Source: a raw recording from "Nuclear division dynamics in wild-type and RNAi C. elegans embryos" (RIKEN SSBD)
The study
A collection of 3D time-lapse recordings of early C. elegans embryos, either wild type (N2) or with one gene silenced by RNAi, made to measure nuclear division dynamics.

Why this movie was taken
It is one recording of many, not chosen for what it shows, and may be uneventful. One embryo is filmed after RNAi listed as klp-19 (Y37D8A.14); the record pairs these names, but the sequence name may belong to another gene, so the target is somewhat unsure. Imaging is label-free DIC: there is no fluorescent marker, and grey levels reflect optical relief, not the amount of any molecule. The six panels are six focal planes of the same embryo, 3.5 µm apart, in reading order, so a nucleus can pass from one panel to the next. Scale 0.158 µm per pixel. 180 frames, 40 s apart, 0 to 119.3 min; time since fertilisation is not recorded and anterior is not marked. Each frame was shrunk and divided by its median brightness, so overall brightness changes over time cannot be read. 23 frames are missing and black; these are gaps in the copy, not events. The RNAi method and timing are not given.

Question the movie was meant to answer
When and where do nuclei divide in this embryo, and how do these dynamics compare with wild-type embryos?

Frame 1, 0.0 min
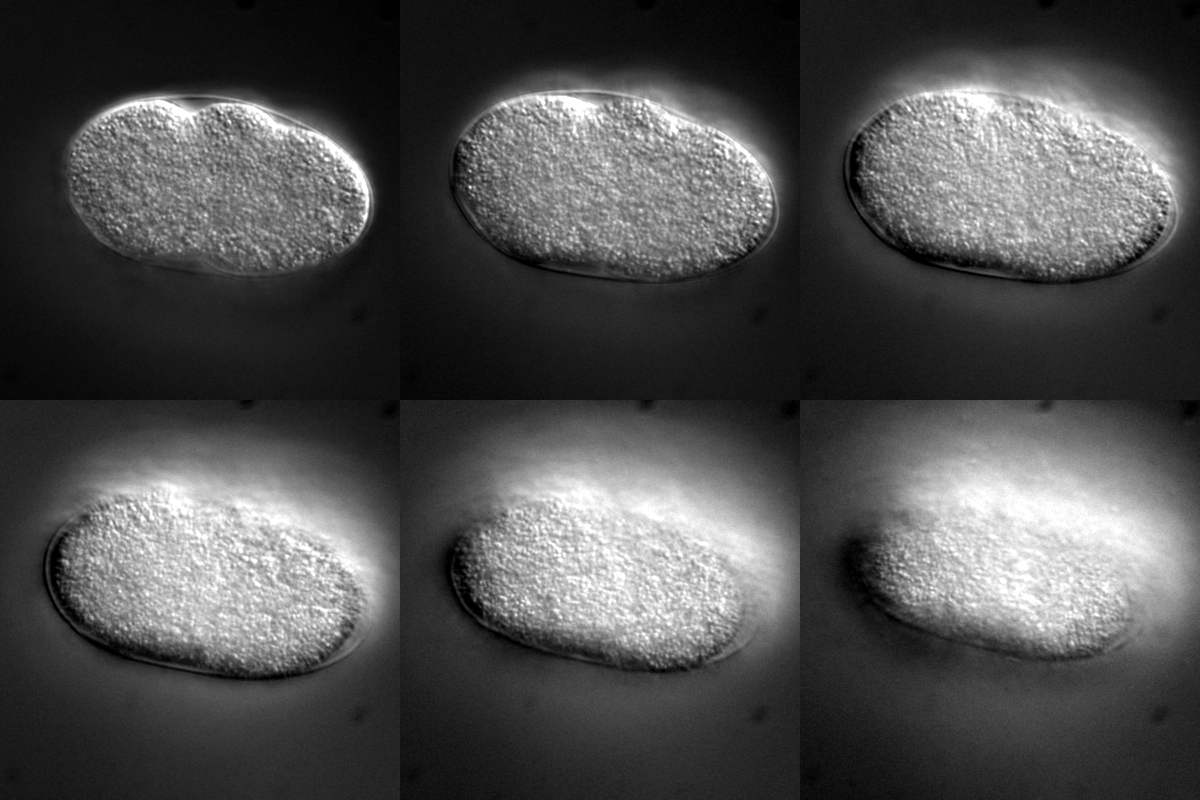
This is a single C. elegans zygote inside its eggshell, its cytoplasm packed with yolk and lipid granules that give DIC its rough texture. Nuclei and spindles exclude these granules, so they should show up as smooth areas, and that is how division can be timed without a marker. In wild type, the egg completes meiosis, maternal and sperm pronuclei form and meet, and an off-centre spindle splits the zygote into a larger anterior AB and a smaller posterior P1, which then divide asynchronously. If the RNAi target is KLP-19, a kinesin-4, other work shows that it helps chromosomes align on the spindle and segregate. Its loss could leave lagging chromatin, misshapen or extra nuclei, or delayed division, although the target's identity is not certain.

At the start, the zygote is undivided and its actomyosin cortex is probably contracting: the surface folds inward in one clear notch and a shallower neighbour on one side, with no membrane crossing the cell. Such ruffling is typical between late meiosis and pronuclear migration. No distinct pronucleus clears the granules in any plane, so the pronuclei are probably still small, not yet formed or out of focus. The notch could also be an early pseudocleavage furrow, which would normally relax; one frame cannot decide.

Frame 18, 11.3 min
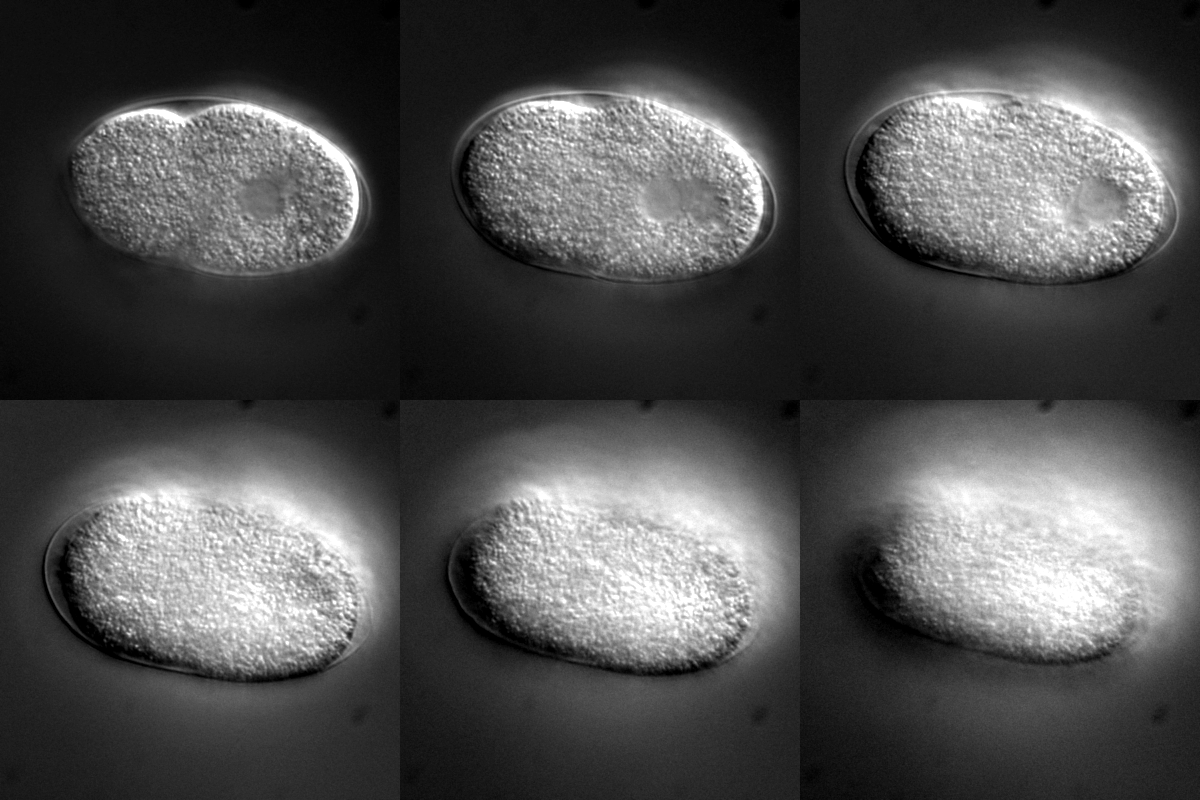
The zygote has moved into pronuclear stages, and its two pronuclei are now meeting near one end. By about 3 to 4 min a granule-free pronucleus lay against the cortex at that end. At 5.3 min a second, smaller clear zone appeared near mid-cell, and by about 7 min a larger one lay roughly two thirds of the way toward that end, probably the same pronucleus arriving. The cortical one moved inward to join it, and from about 9 min the two adjoin in a two-lobed clear zone in the second plane, with no spindle yet visible.

In wild type, sperm-derived centrosomes nucleate microtubules along which dynein draws the oocyte pronucleus to the sperm pronucleus, meeting in the posterior half. That end is therefore probably posterior, with the sperm pronucleus forming at its cortex and the oocyte pronucleus travelling to it. An extra pronucleus from faulty meiosis is a less likely source of two lobes.

The shallower notch has gone, while the main one persists near mid-cell and no membrane crosses the cell. This now favours a pseudocleavage furrow, with cortical actomyosin contracting on the anterior side and quieter posteriorly. Nothing here yet tests chromosome segregation in mitosis.

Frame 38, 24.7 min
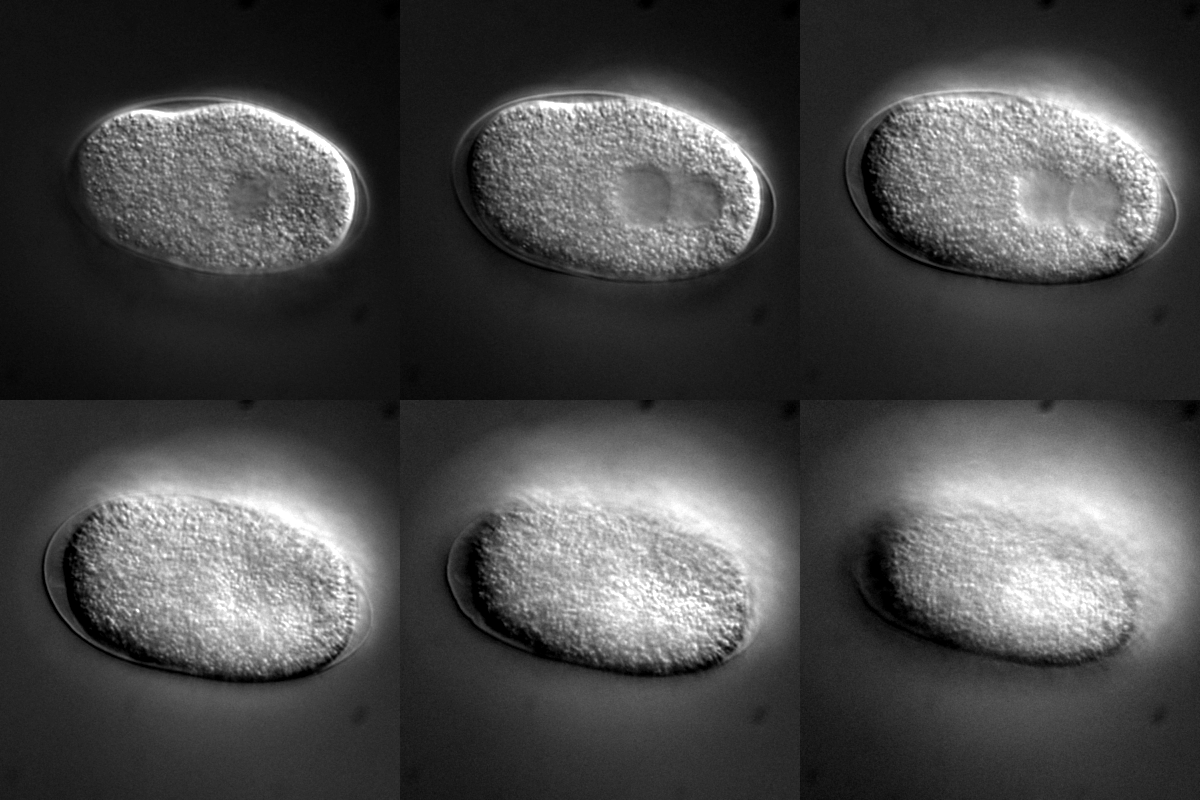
The zygote is still in late prophase, with two paired pronuclei swelling and its pseudocleavage furrow relaxing. The two lobes have resolved into two smooth, round nuclei pressed together along the long axis. A boundary still separates them, so their envelopes have probably not yet broken down. Both enlarge, probably by importing proteins as chromatin condenses. With no third nucleus evident, the simplest reading is one maternal and one sperm pronucleus.

The furrow stays deep until about 20 min, then opens to a shallow dip by 24.7 min, as expected when anterior actomyosin contraction subsides before mitosis.

The pair's inner edge reaches slightly farther toward mid-cell, largely through growth, but the pair remains in the probable posterior half. In wild type, dynein pulling on microtubules centres and rotates the pair within several minutes of meeting. More than 13 min of contact therefore looks slow, although unrecorded temperature could explain this as well as RNAi. No spindle is visible, so chromosome alignment remains untested.

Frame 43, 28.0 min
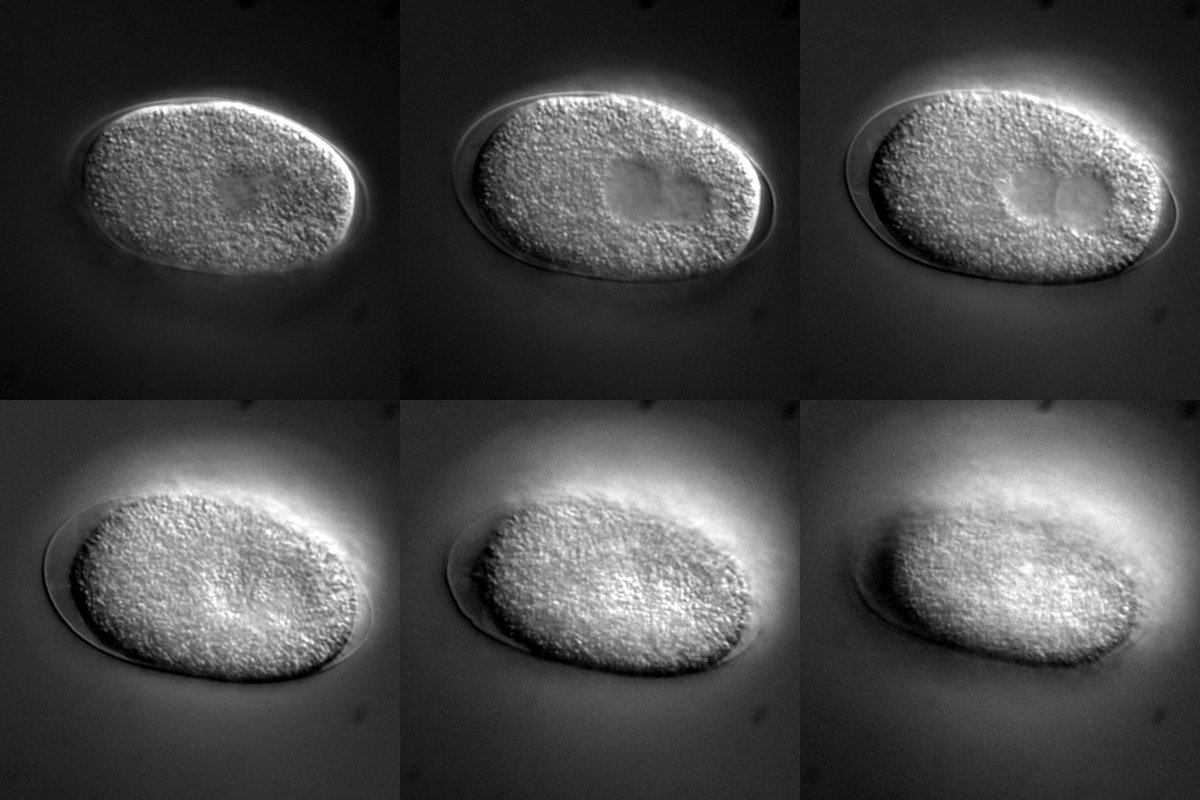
The zygote has finished relaxing its pseudocleavage furrow and is centring its pronuclei, but it is still in prophase. The remaining dip flattens away by about 27 min without leaving a membrane, so this was a transient contraction of anterior actomyosin, not a failed cytokinesis. The cell also draws back slightly from the shell at the probable anterior end, perhaps as its cortex rounds up before mitosis.

Both the leading and trailing edges of the pronuclear pair now lie a little nearer mid-cell, so the pair is moving as a unit, not only growing. Dynein pulling on astral microtubules probably drives this slow shift. The contact face still lies across the long axis, with no clear rotation yet; in wild type, rotation brings the centrosomes flanking that face onto the axis.

The boundary is less distinct in one plane but remains in the next, so envelope breakdown is not established. No spindle is visible, leaving chromosome alignment untested.

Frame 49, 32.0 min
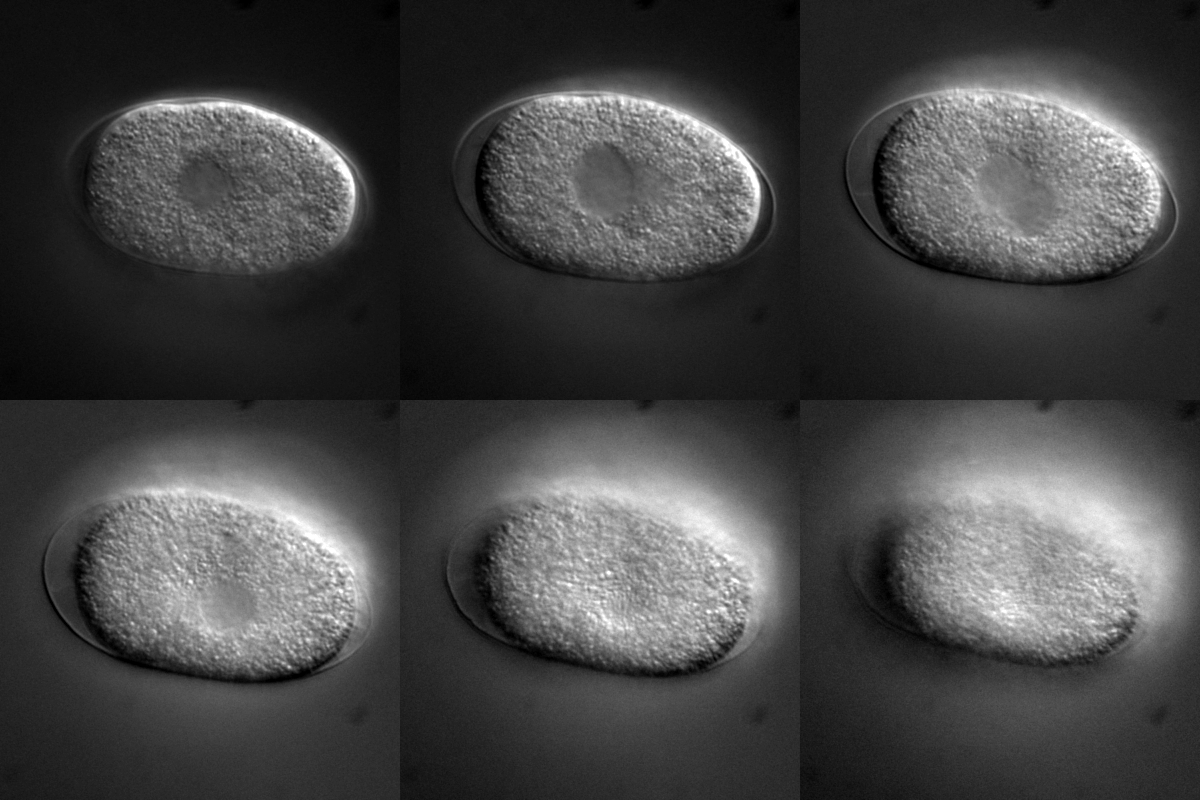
The zygote has now centred its pronuclei and nearly finished turning them, so it is almost ready to build the first spindle. From about 29 min the pair tilts out of the imaging plane: the leading nucleus shifts into the first two planes while the trailing one sinks into the fourth. By 32 min the two lie within about 4 µm of each other along the long axis, on either side of mid-cell, with the oblique clear zone in the third plane linking them. The pair as a whole has moved about 7 µm, roughly a seventh of the cell's length, in 4 min, much faster than before; the trailing nucleus moved about twice as far as the leading one because the pair was also rotating.

This turn of most of a quarter should bring the unseen centrosomes, which flank the contact face, close to the long axis. Dynein pulling on astral microtubules is the likely driver, so the earlier slowness now looks like a delay rather than lost pulling force.

The clear zones remain rounded and no spindle is distinct. Envelope breakdown is therefore unproven, and chromosome alignment, the step KLP-19 loss should affect, is still untested.

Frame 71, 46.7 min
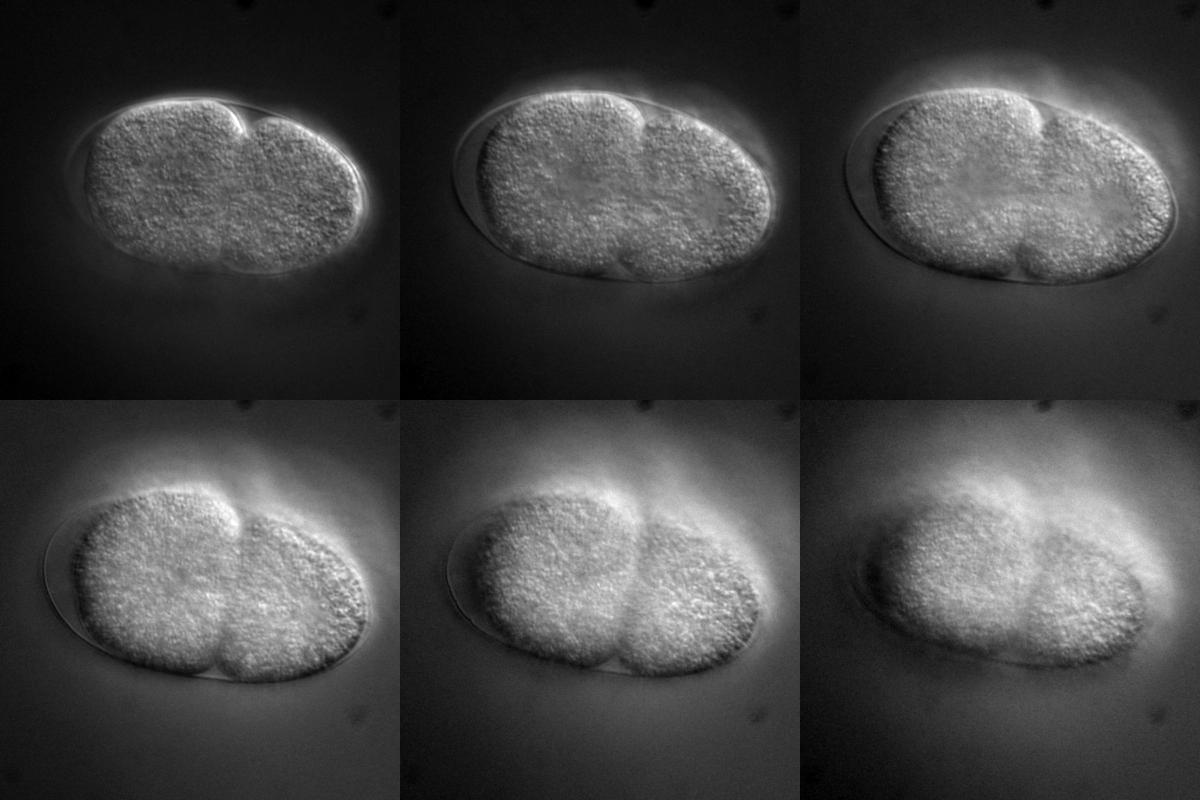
The zygote has gone through its first mitosis and is now in cytokinesis. The paired pronuclei stay rounded at 34.7 min, blur by 36.7 min, shrink in depth by 38.7 min and are replaced by one ill-defined clearing at 40 min, so their envelopes probably broke down at about 38 to 40 min, some 30 min after the pronuclei met. A smooth band then lies along the long axis at 42 to 44 min, as expected when spindle microtubules exclude granules. This supports the earlier inference that the centrosomes had rotated onto that axis.

No furrow is evident at 44 min, but the surface dents at 45.3 min and by 46.7 min it cuts in from both sides. A boundary crosses the cell in the deeper planes, while cytoplasm still looks continuous in the second and third. An actomyosin ring, probably placed by spindle signals, is closing unevenly. The larger cell forms at the probable anterior end, fitting AB and P1 and supporting the axis assignment.

Envelope breakdown to furrow takes about 6 min, against about 4 min in a wild-type embryo of this collection, so most of the first-cycle delay came before mitosis. Chromosomes are not resolved. Lagging chromatin from KLP-19 loss remains possible; the daughter nuclei should be more informative.

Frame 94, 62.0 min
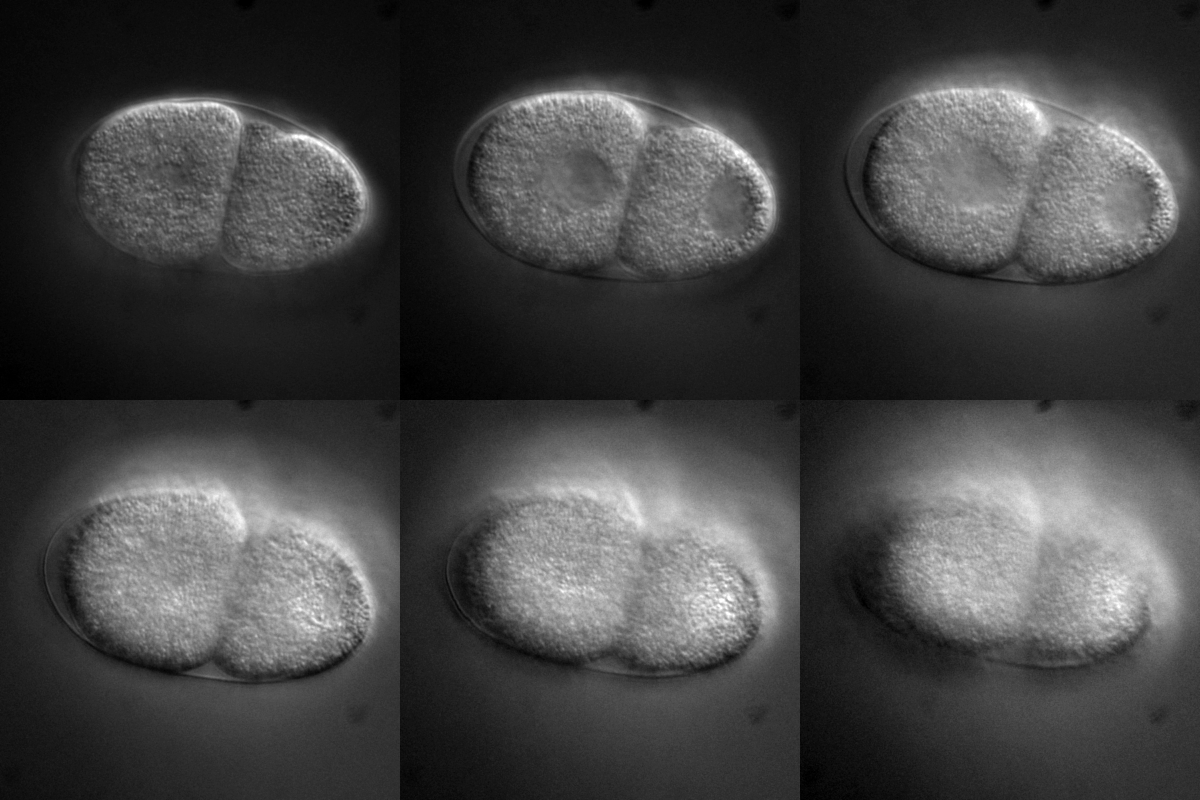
The embryo has completed its first cytokinesis and AB and P1 are in their second cell cycle, with neither cell dividing yet. By 49.3 min a continuous membrane separates them in the planes where cytoplasm was still connected, so the furrow completed. Each daughter then rebuilds a nucleus: granule-free zones are clear by 54.7 min and sharper afterward, probably as new envelopes import protein and swell.

The P1 nucleus travels from mid-cell at 54.7 to 56.7 min to close beneath the posterior cortex by 62 min. Microtubule pulling on its centrosomes is a likely driver, though cytoplasmic flow could contribute. AB's larger, softer-edged clear zone stays nearer the P1 contact. AB also spreads back toward the shell, as expected when the cortex relaxes after division.

One main clear zone per cell argues against gross missegregation, but small chromatin fragments could go unseen. In wild type AB divides first, often about 15 min after the first cleavage, so its delay is not yet clearly abnormal at an unknown temperature.

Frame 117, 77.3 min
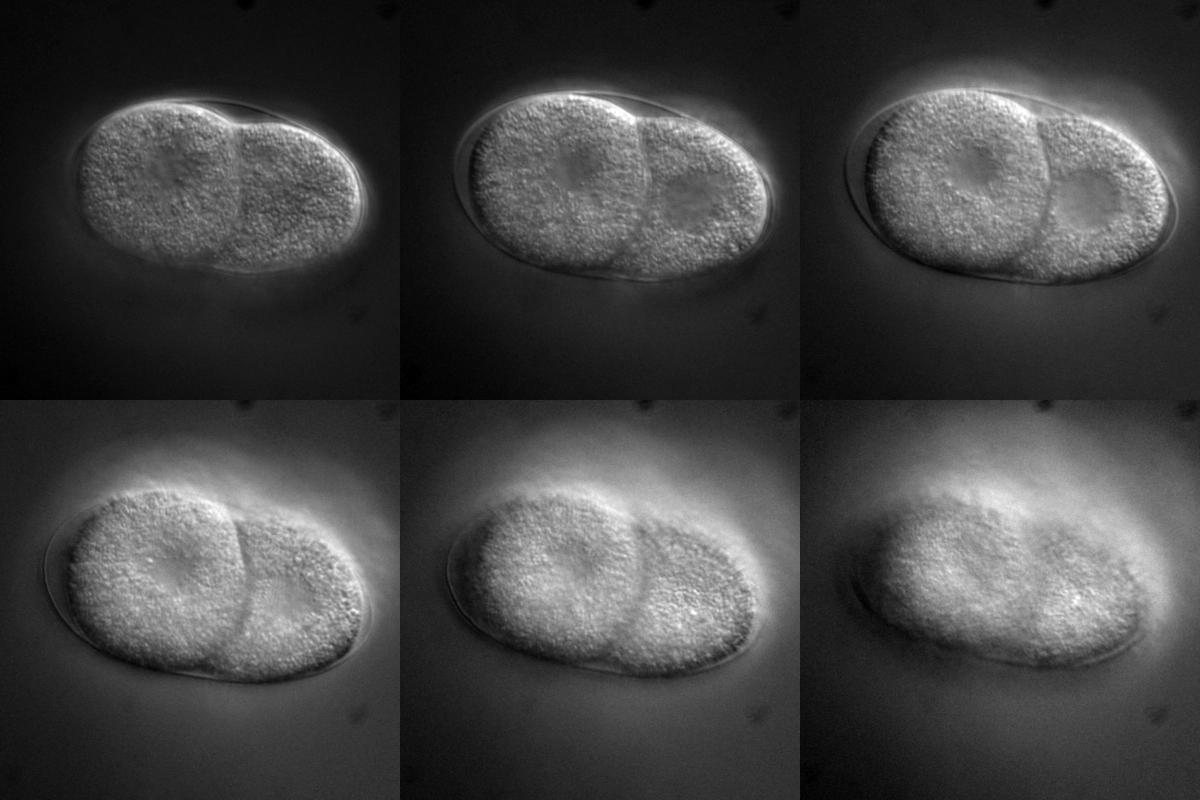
AB is entering mitosis while P1 remains in prophase, so the normal order of division is preserved. AB's nucleus is large and sharply rounded at 69 to 72 min, blurs by 74.6 min, and is a smaller, irregular clear zone by 77.3 min. Its envelope has probably broken down, at about 74 to 76 min, letting granules press in around a forming spindle. AB also rounds up, bulging its contact face into P1, as expected when mitotic cortical tension rises. AB's clear zone runs through about five planes, so its spindle may lie steeply to the image plane, compatible with the transverse AB spindle of wild type.

P1's nucleus, still round, leaves the posterior cortex and drifts to mid-cell, then slightly toward AB, as it also does in wild-type embryos of this collection. Dynein pulling on its centrosomes, which in wild type also rotates them onto the long axis, is a likely cause.

AB's envelope breaks down about 30 min after furrowing began, against roughly 11 to 13 min in wild-type recordings of the collection, about two and a half times as long. With the slow first cycle, that suggests slowing of interphase and prophase, from cool conditions or RNAi. Chromosome alignment remains unresolved.

